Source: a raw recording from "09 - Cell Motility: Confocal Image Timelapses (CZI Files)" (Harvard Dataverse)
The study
Live cells carrying a constitutive red reporter were imaged hourly in hydrogels (3D culture inferred) in three conditions: Control, Stiff and CondMed (inferred to mean untreated, gel stiffening and conditioned medium). Each had three gels and three fields per gel, in four sessions. Species, cell type and gel composition are not stated.

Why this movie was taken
It is one recording of many, made for cell tracking and not chosen for an event; it may be uneventful. This is Stiff, gel 3, field 1. Both panels show the same 639 µm field (10x/0.30 confocal). Left, grey: red reporter, maximum projection of 27 planes (nominal step 5.67 µm), so depth is lost. Right: the same signal in red over one middle brightfield plane, used by the authors to track gel drift. There are 11 frames, 1 h apart, labelled hours 2-12; what hour 0 marks and when stiffening was done are unknown. Drift is uncorrected: motion shared by the whole field is gel or stage drift, and cells may brighten or fade by changing depth. Contrast is fixed within the movie, with gamma 0.65; the brightest parts saturate. Brightfield objects without red may still carry the reporter. Large round brightfield outlines are unidentified.

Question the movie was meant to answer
Do individual cells move or change shape relative to the gel over these 10 h, and if so how?

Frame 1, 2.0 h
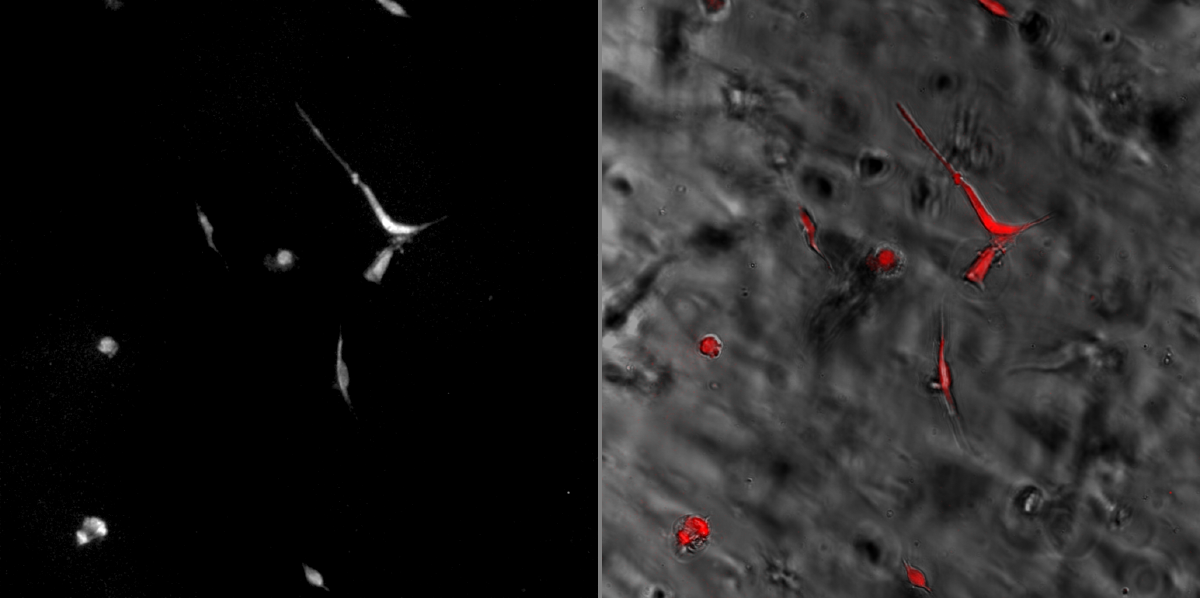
A sparse population of reporter-carrying cells sits in a hydrogel, apparently embedded in 3D, and has already split into round and elongated forms. In other 3D cultures, mesenchymal-type cells push actin-rich protrusions into the matrix, grip it through integrins and pull with actomyosin (PMC3857815). To advance they must also squeeze through, deform or degrade the polymer around the body. A stiffer gel gives firmer anchorage, but tighter crosslinking can slow the cell's clearing of space (PMC9036035), so stiffening could either help or hinder movement. The hourly images test which cells extend, retract or travel relative to the gel.

At 2 h, the most spread cell has sent a thin process well over 100 µm from a thick, bent body, with a short tapered branch on another side. The blunt lobe beside it may be part of that cell or a neighbour touching it. Several spindle cells taper at their ends, suggesting they already have traction along one axis. Other cells remain compact and round, roughly 20 µm across. The lower lumpy one differs: its brightfield outline is about 45 µm wide, with a short spike, and its reporter lies in two unequal masses that leave part of the outline unlabelled. It could be one large vacuolated cell or a small cluster. The round cells could be unspread, confined, dividing or dying, and one frame cannot separate these. Nor can it show migration yet.

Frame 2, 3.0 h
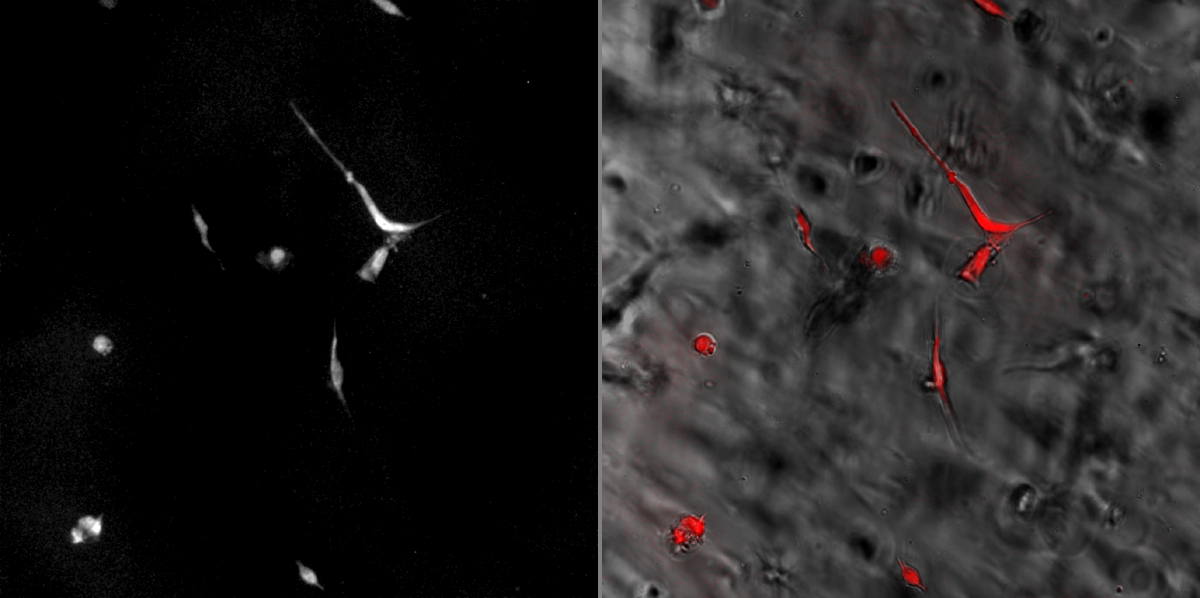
The cells largely hold their positions in the gel. Nearly every cell, along with unlabelled marks in the matrix, shifts together by about 6 µm, which is gel or stage drift. The most spread cell keeps its long process and side branch, and the blunt lobe stays against it. Its reach is therefore a standing attachment over this hour, probably balanced between pull and matrix resistance.

Faint ends become easier to see, but this is weak evidence for growth, because all reporter cells brighten by roughly a tenth and a background haze appears. In the central spindle, reporter shows perhaps 5-10 µm farther along the upper process while the body stays put. Brightfield already showed a thin process there, so this could be cytoplasm thickening an existing extension, or simply better visibility. In the lower lumpy cell, reporter now fills the short spike that brightfield already showed, while its two reporter masses stay in place; an existing protrusion has gained visible cytoplasm rather than a new one forming. The other round cells remain compact, with no sign of spreading.

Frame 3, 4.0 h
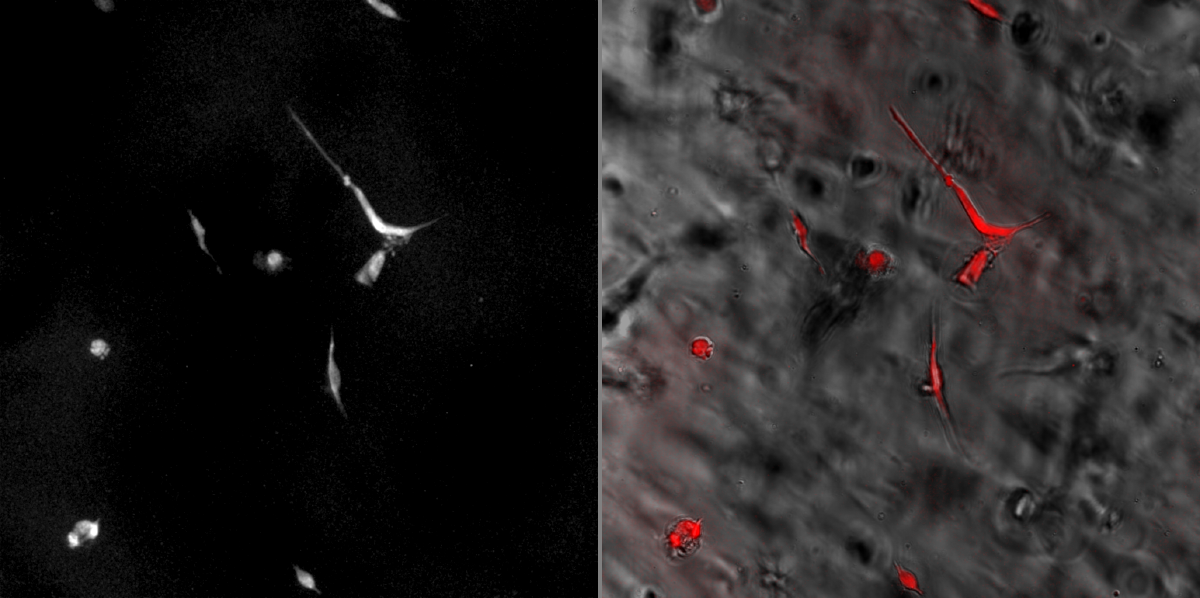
The elongated cells hold their positions for another hour. The whole field shifts together by about 5 µm, so this is drift again, and the most spread cell keeps its long process and overall reach within it. Its contacts and the surrounding gel are probably still balancing its pull. Its side branch carries somewhat more reporter along the same thread, without a clear advance of the tip, so cytoplasm may be moving into a protrusion that already exists; the rising haze makes this tentative. Fine reporter-filled strands join this cell to the blunt lobe, but they could be thin bridges within one cell or contacts between two.

The central spindle's upper process reaches no farther, so last hour's apparent advance has not become sustained outgrowth. The left spindle also keeps both its ends and its overall form.

The rounded cells change little. The lower lumpy cell keeps its smaller bright mass, its broader mass and its spike in the same arrangement. The far-left round cell keeps small reporter-bearing lobes on one side, set off by narrow gaps as before, perhaps blebs or the rim around a vacuole. Neither cell has spread.

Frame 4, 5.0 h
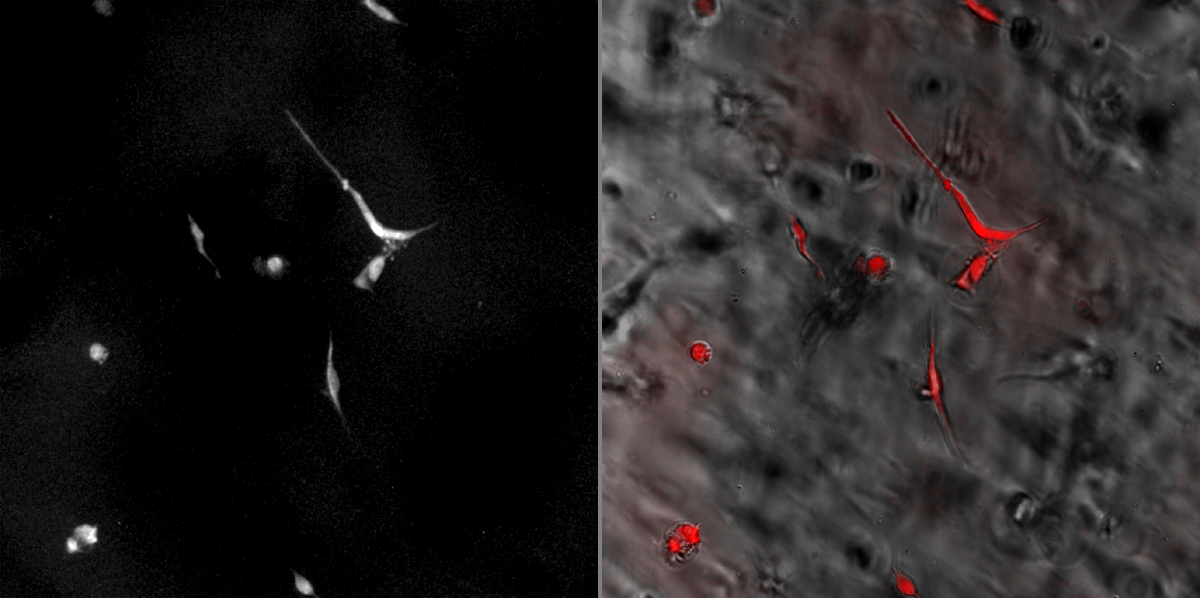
The spread cells stay anchored for a third hour, while the clearest remodelling is in the blunt lobe. Its reporter now resolves into two parts: a bright oval mass on the side nearest the spread cell and a dimmer fan at the far, forked end, with a fainter stretch between them. The far end has not moved relative to the gel, so cytoplasm is probably being drawn toward one end of an anchored outline. If the lobe is a separate cell, it may be gathering its body; if it belongs to the spread cell, material is shifting within one cell. The fine strands to the spread cell remain.

The lower lumpy cell keeps its two unequal reporter masses and its spike inside the same outline. Division is unlikely from this picture, because the unequal, ragged pieces have been there from the start. The far-left round cell keeps its side gaps.

The central spindle's reporter may trail faintly farther down its lower process, while the body only follows the roughly 5 µm field drift. That process was already visible in brightfield, so cytoplasm may be filling it, or it has tilted into focus. The most spread cell keeps its long process, showing no net migration.

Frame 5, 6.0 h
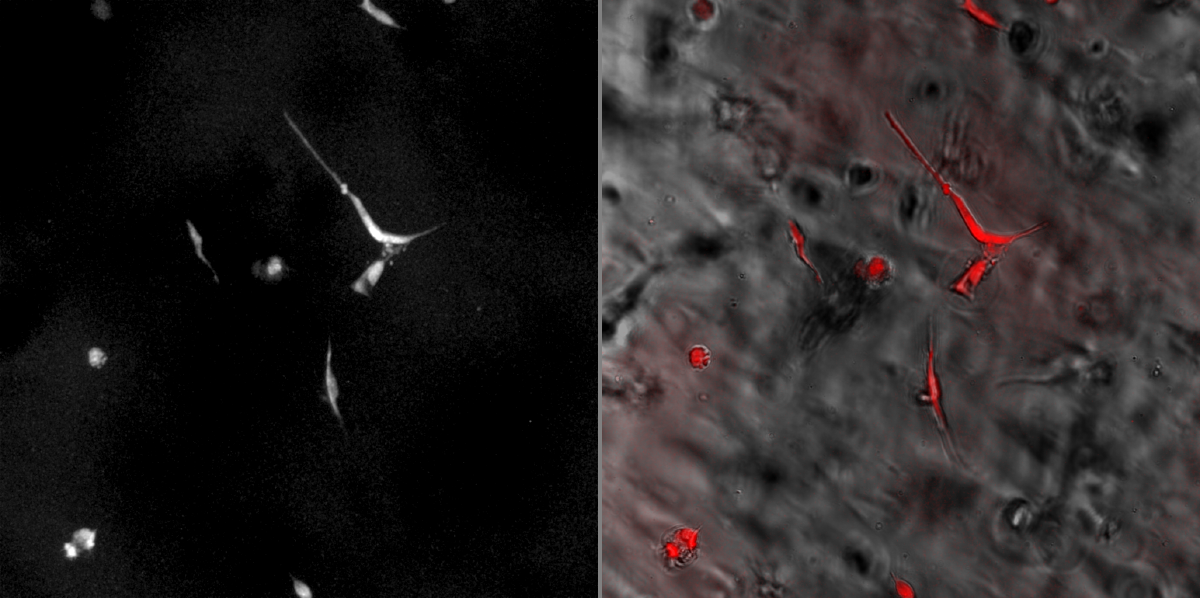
The elongated cells still hold their positions, moving only with the roughly 5 µm field drift. The central spindle keeps reporter in its lower process, fading out along a thin line that brightfield carries farther, so neither outgrowth nor retreat is clear at that end.

The most spread cell keeps its long process. Its short side branch looks 5-10 µm longer than an hour ago, but its faint tip only returns to about where it lay at 4 h. Cytoplasm has probably refilled an existing thread, or the tip has come back into view; it is not new ground. The blunt lobe stays attached, with its oval mass and forked end still distinct.

The central round cell briefly changes form: its bright core bulges to one side and looks double, stretching from about 16 to 18 µm, while the cell stays in place. A bleb, a shift of cytoplasm around an internal body, or a turn of the cell could produce this, and the size of the change is too small to suggest spreading. The far-left round cell keeps its side gaps. The lower lumpy cell keeps its ragged masses within one round outline; this looks neither like spreading nor completed division.

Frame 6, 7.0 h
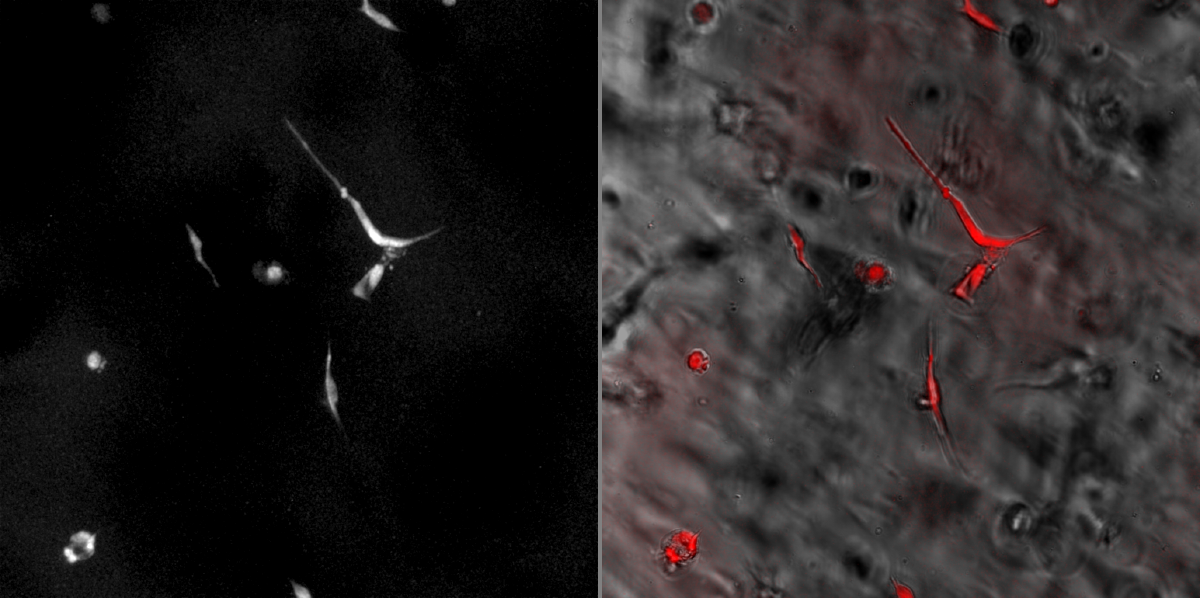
The lower lumpy cell is rearranging its interior without spreading. For the first time a clear band of reporter runs along one rim of the labelled region and joins its two masses, closing a ragged ring around a dim centre, still inside one round brightfield outline. The two masses are therefore probably not separated daughter cells. Cytoplasm displaced around a large vacuole would look like this, although a neighbour wrapping another cell, rotation into view or a slowly failing cell is not excluded. The far-left round cell's reporter is more compact, with small gaps on one side. The central round cell has lost last hour's bulge, so that was a passing change.

The elongated cells remain anchored, moving only with the roughly 4 µm field drift. The most spread cell keeps its long process. Its side branch does not reach farther, but it brightens along its outer part although the surrounding haze does not rise, so cytoplasm is probably filling this existing protrusion. The blunt lobe's oval mass continues to gather toward the spread cell while the forked end stays put. After five hours of imaging, shape change remains local, with no clear migration through the gel.

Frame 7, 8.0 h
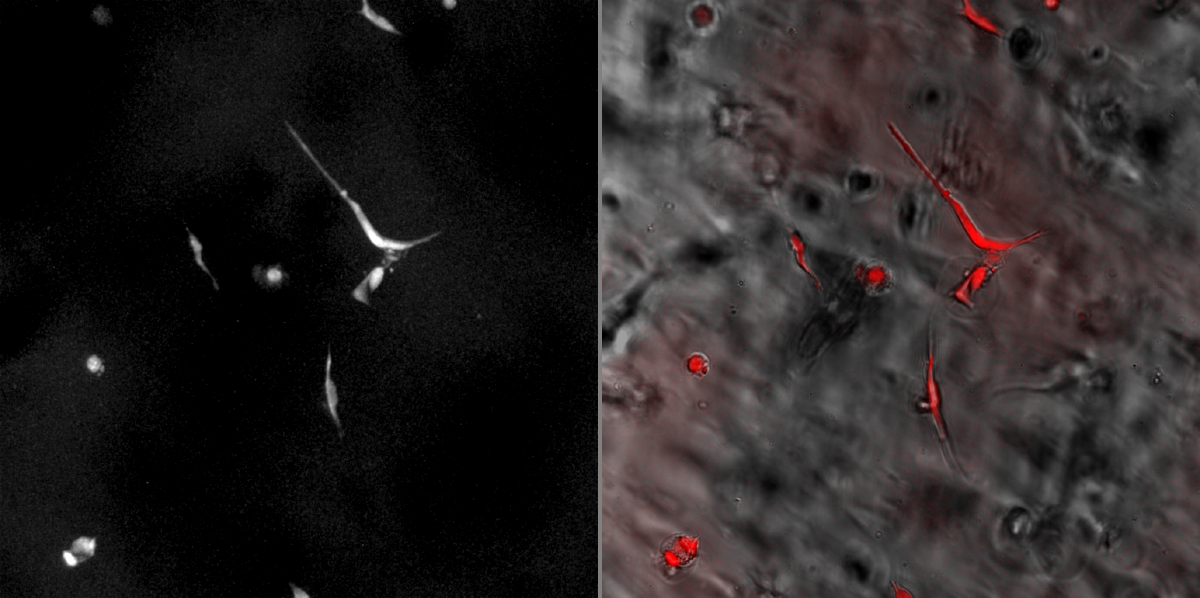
The elongated cells are shifting cytoplasm within anchored outlines rather than travelling. In the left spindle, reporter thins in the upper end to a faint thread and the thicker body now starts lower, yet both tips follow only the roughly 3 µm field drift. Cytoplasm has probably drawn back from a process that is still attached, although a slight tilt through focus could look similar. The blunt lobe's oval mass is shorter and brighter beside the spread cell, and the neck behind it is thinner, while the forked end stays in place; the gathering seen over the previous hours continues. The spread cell keeps its long process and side branch, which brightens a little more, and the central spindle shows no clear gain or loss.

In the lower lumpy cell the ring's dim centre becomes less distinct, and the smaller mass is now a solid, bright bar. The rim band still links it to the broader mass, so the cell has not gone back to separate pieces. This could be cytoplasm closing over a vacuole or a change of view in projection, and a failing cell remains possible. The far-left round cell keeps its side gaps and does not spread.

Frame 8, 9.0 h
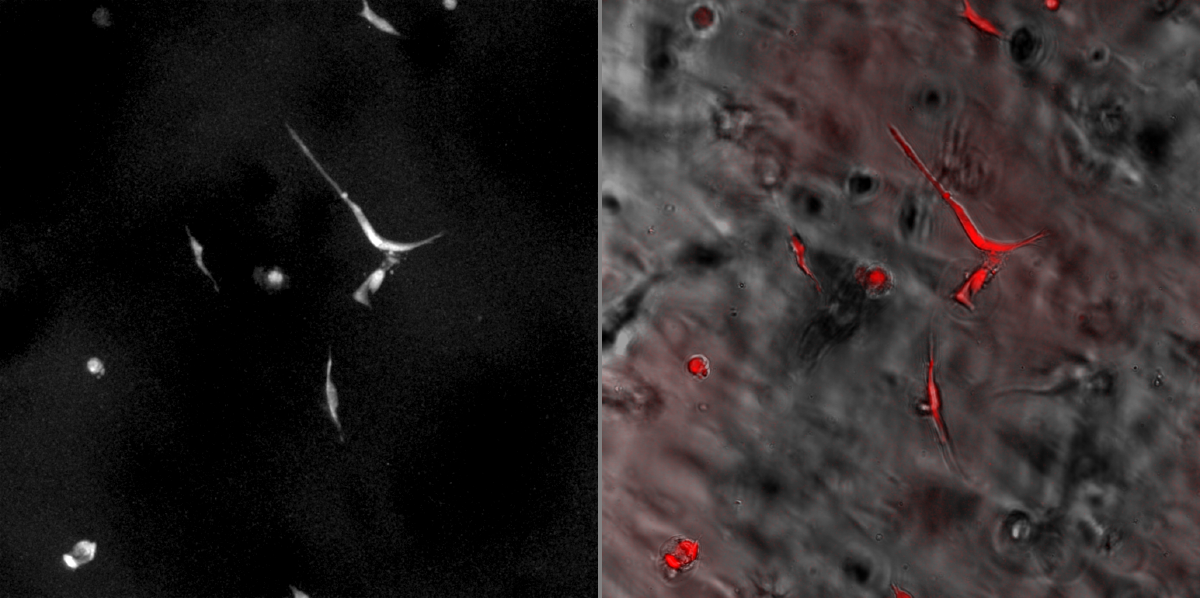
The elongated cells remain anchored while cytoplasm keeps filling some of their thin ends. The spread cell's long process and both ends of the central spindle move only with the roughly 2 µm field drift, but the spread cell's side branch is brighter toward its tip, and the central spindle's reporter is stronger farther down its lower process. Neither change needs the cell to take new ground, since both processes were already there; a little of the gain may come from the brighter haze. In the left spindle, the upper thread shows slightly more reporter than an hour ago, so last hour's thinning was not the start of a retraction that pulls the body along. The blunt lobe holds its compact oval mass and forked end. These cells are probably keeping stable adhesions to the gel while their pull is balanced by its resistance.

The lower lumpy cell keeps its bright bar, its broader mass and the rim band joining them, inside the same round outline, with the broader mass dimmer in its middle. The arrangement is now persisting rather than breaking up, though its cause is still unclear. The far-left round cell keeps its side gaps, and the central round cell keeps a dimmer lobe against its bright core; neither is spreading.

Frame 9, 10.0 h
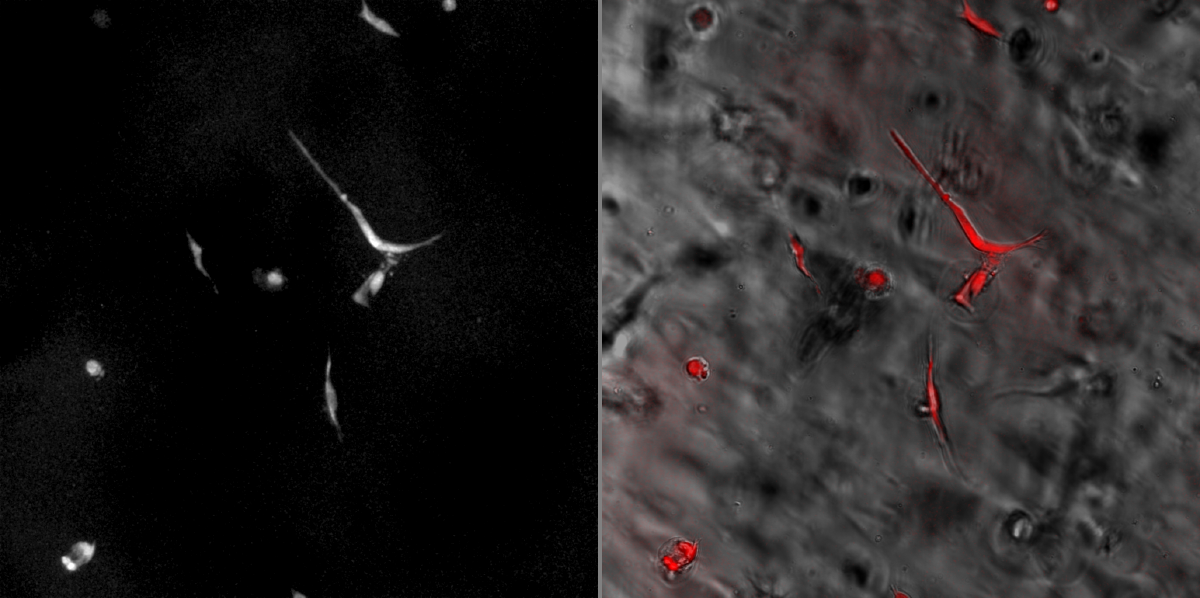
The elongated cells stay anchored for another hour, with only slight changes at their thinnest ends. The spread cell's long process may have drawn back about 5 µm: its reporter-filled tip lies closer to the small swelling along the process, while the swelling, bent body and blunt lobe follow only the roughly 2 µm field drift. A weakened tip adhesion or cytoplasm drawn back from the end could explain this. All reporter cells dim together by about a fifth this hour, so faint ends must be read cautiously. The side branch keeps its reach despite that dimming, which supports real filling of this process.

In the left spindle, the lower process thins and its reporter breaks just before the end, leaving a detached-looking speck, as it also looked at 2-3 h. Its tip has not moved. Cytoplasm may be draining from a still-attached process, but the shared dimming could account for much of the break.

The lower lumpy cell keeps its bright mass, now slightly two-lobed, joined to the broader mass by a fuller band along the rim inside its round outline. The other round cells do not spread.

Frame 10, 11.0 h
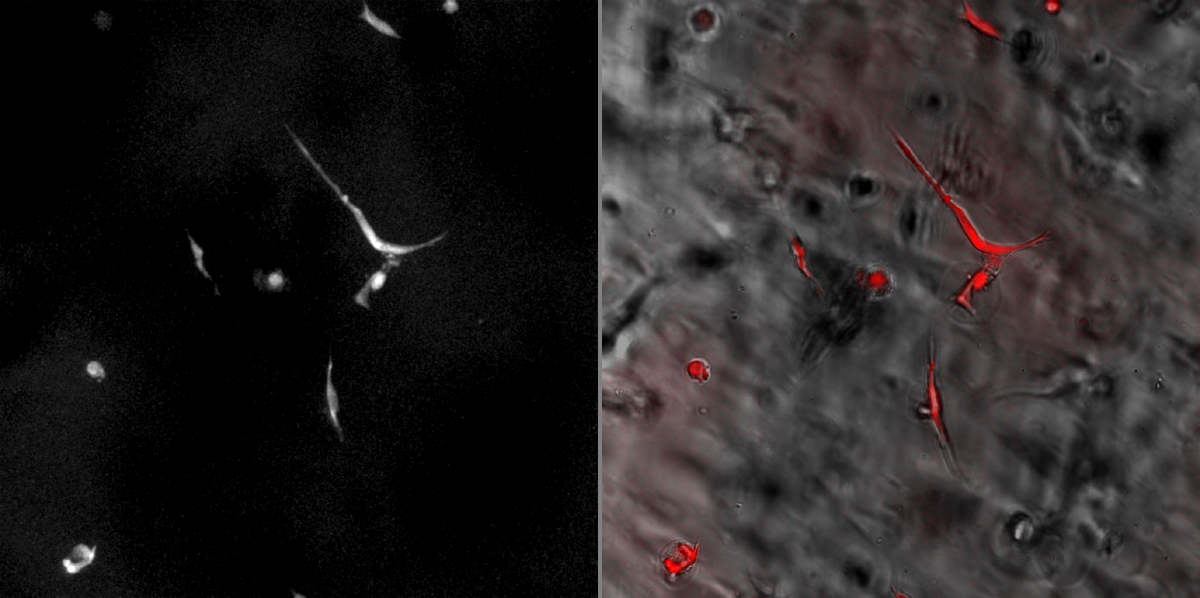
The spread cell is still anchored, but its long process is active at the end. Its reporter-filled tip now tapers to a fine thread reaching roughly 8-10 µm farther from the swelling along the process, while the swelling and bent body follow only the roughly 2 µm field drift. Last hour's slight shortening was therefore not the start of retraction. The cell probably pushed out a thin protrusion or refilled an attached end, though the tip is faint and must persist.

The blunt lobe's reporter has bunched into a rounder, brighter mass near the spread cell, leaving a narrower neck to its forked end, which stays in place. This is a marked step in a gathering that has run for hours: the bright mass is now about 18 µm long, where the reporter filled about 32 µm at 2 h. Either cytoplasm is moving within an anchored outline, or a neighbouring cell is rounding up while one end stays attached.

The left spindle's lower speck is still separated from the body by a dim stretch, with its tip in place. In the lower lumpy cell the rim band is thicker, so its two masses form one open arc around a dim area. The far-left round cell keeps its side gaps without spreading.

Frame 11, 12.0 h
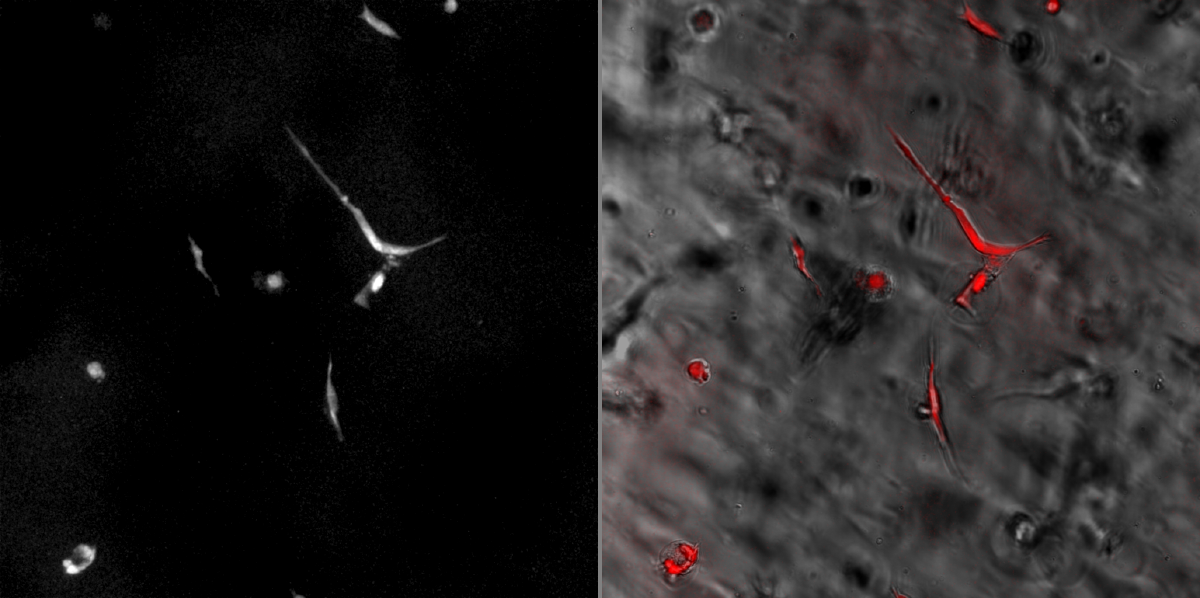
The spread cell stays anchored and keeps last hour's gain: its long process reaches just as far from the swelling, so that tip extension persisted but did not continue. Its side branch holds its direction, reach and reporter filling even though all reporter cells dim by roughly a tenth; at similar haze, it now carries more than twice the reporter it had at 4 h along its middle. In the blunt lobe, the bright mass stays compact, slightly more elongated along the lobe's axis, and the forked end holds while the neck between them is faint. Body and far end are nearly separate in the reporter, as in a cell that has gathered its cytoplasm without releasing its grip.

The left spindle's lower speck is joined by a faint thread again, so there is no sign that this process detached. Its upper reporter and the central spindle's upper reporter look slightly shorter at their faintest ends, but the shared dimming is enough to explain this, and brightfield still shows the central process there.

The lower lumpy cell keeps its open arc of reporter. Over ten hours, these cells remodelled locally without clear migration or new spreading; without comparison to control gels, stiffness cannot be credited.

